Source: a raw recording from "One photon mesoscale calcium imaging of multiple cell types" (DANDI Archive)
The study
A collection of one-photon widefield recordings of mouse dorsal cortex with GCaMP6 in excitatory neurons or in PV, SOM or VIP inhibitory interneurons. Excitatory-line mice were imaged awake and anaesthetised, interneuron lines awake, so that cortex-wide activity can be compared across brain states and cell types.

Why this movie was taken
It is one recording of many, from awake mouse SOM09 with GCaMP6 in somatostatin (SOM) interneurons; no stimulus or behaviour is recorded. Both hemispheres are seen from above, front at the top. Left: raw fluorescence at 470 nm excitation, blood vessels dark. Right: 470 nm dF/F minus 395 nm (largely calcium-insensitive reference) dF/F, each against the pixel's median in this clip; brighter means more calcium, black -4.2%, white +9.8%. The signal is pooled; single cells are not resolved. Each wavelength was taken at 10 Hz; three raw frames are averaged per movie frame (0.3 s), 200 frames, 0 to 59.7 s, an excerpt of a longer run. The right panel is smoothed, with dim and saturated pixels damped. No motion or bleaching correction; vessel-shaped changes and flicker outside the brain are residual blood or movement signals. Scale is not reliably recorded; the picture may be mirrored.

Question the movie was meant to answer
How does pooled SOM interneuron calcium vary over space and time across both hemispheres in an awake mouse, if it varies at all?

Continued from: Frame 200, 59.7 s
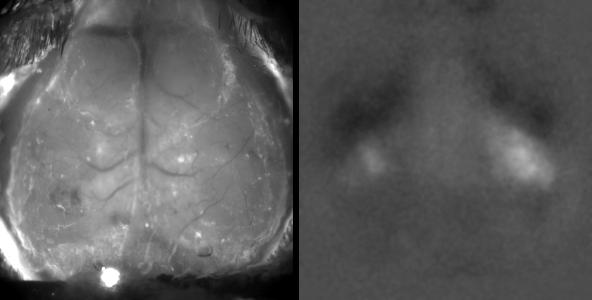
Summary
SOM interneurons inhibit pyramidal dendrites; in other work, local pyramidal firing drives them and VIP interneurons suppress them. Here their pooled GCaMP6 signal moved among a few recurring territories, changing within 0.3 to 1 s. It began in paired lateral and frontal-medial patches (0.0 s), probably somatosensory and motor cortex. After a weak bilateral recruitment at 4.5 s, an anterolateral strip was active almost alone in one hemisphere at 5.1 s, and on both sides by 9.9 s. Frontal activity gave way to posterior activity between 23.4 and 27.0 s, extensive bilateral arcs appeared at 28.5 s, and about three quarters of dorsal cortex rose at 55.8 s. Oblique frontal-to-lateral lows recurred, notably at 14.7, 19.2 and 43.8 s. In most, the 470 nm signal fell while the reference was steady or raised, so reduced SOM calcium is likelier than blood absorption. Central-lateral patches were active again at 59.7 s. Shared but unequal pyramidal drive, perhaps linked to movement, could explain the rises, and its loss or VIP inhibition the lows.

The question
Partly answered. Pooled SOM calcium clearly varies, both together and regionally, within a second. A component common to dorsal cortex carries about 60% of the variance; the rest shifts among regions. Homologous sites follow each other closely (correlations about 0.9), yet at 51.3 s posterolateral activity is much stronger in one hemisphere. Rises this fast and local are probably mostly neural. The lows are mixed: at 14.7 s the 470 nm signal is down 3 to 4%, at 42.6 s vessels brighten in both wavelengths, and at 57.0 s both wavelengths dim as blood would make them. At 59.7 s the lows come mostly from the reference. The movie cannot give causes, area identities, single-cell behaviour or absolute activity, and one minute from one mouse cannot show how typical these patterns are.

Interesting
1. Matching territories are recruited together but unequally. Part of this is constant: one hemisphere's swings are typically about 1.2 times larger, perhaps from indicator expression or optics. Events at 5.1, 21.9 and 51.6 s exceed that and go in both directions, so lateralised input, perhaps movement or touch, is a reasonable guess. Filming whiskers and limbs, stimulating one side or silencing callosal input would test it.

2. Posterior or central-lateral activity preceded frontal-lateral activity at 45 to 47 s and 51 to 52.8 s, but frontal activity came first at 23 to 27 s. Over the whole minute frontal and other territories correlate best at zero lag, so a fixed sensory-to-motor sequence is not supported. Longer runs aligned to behaviour would test whether particular movements carry an order.

3. Lows sharply border active patches at 49.5 s and earlier, with the 470 nm signal itself reduced. SOM cells there may lose pyramidal drive or be inhibited by VIP cells. Confidence is fairly high that the deepest lows are not added blood and low about the mechanism; the reference may itself fall slightly when calcium rises, which would exaggerate highs and lows. Simultaneous haemodynamic imaging, two-photon SOM imaging and VIP silencing could separate these.

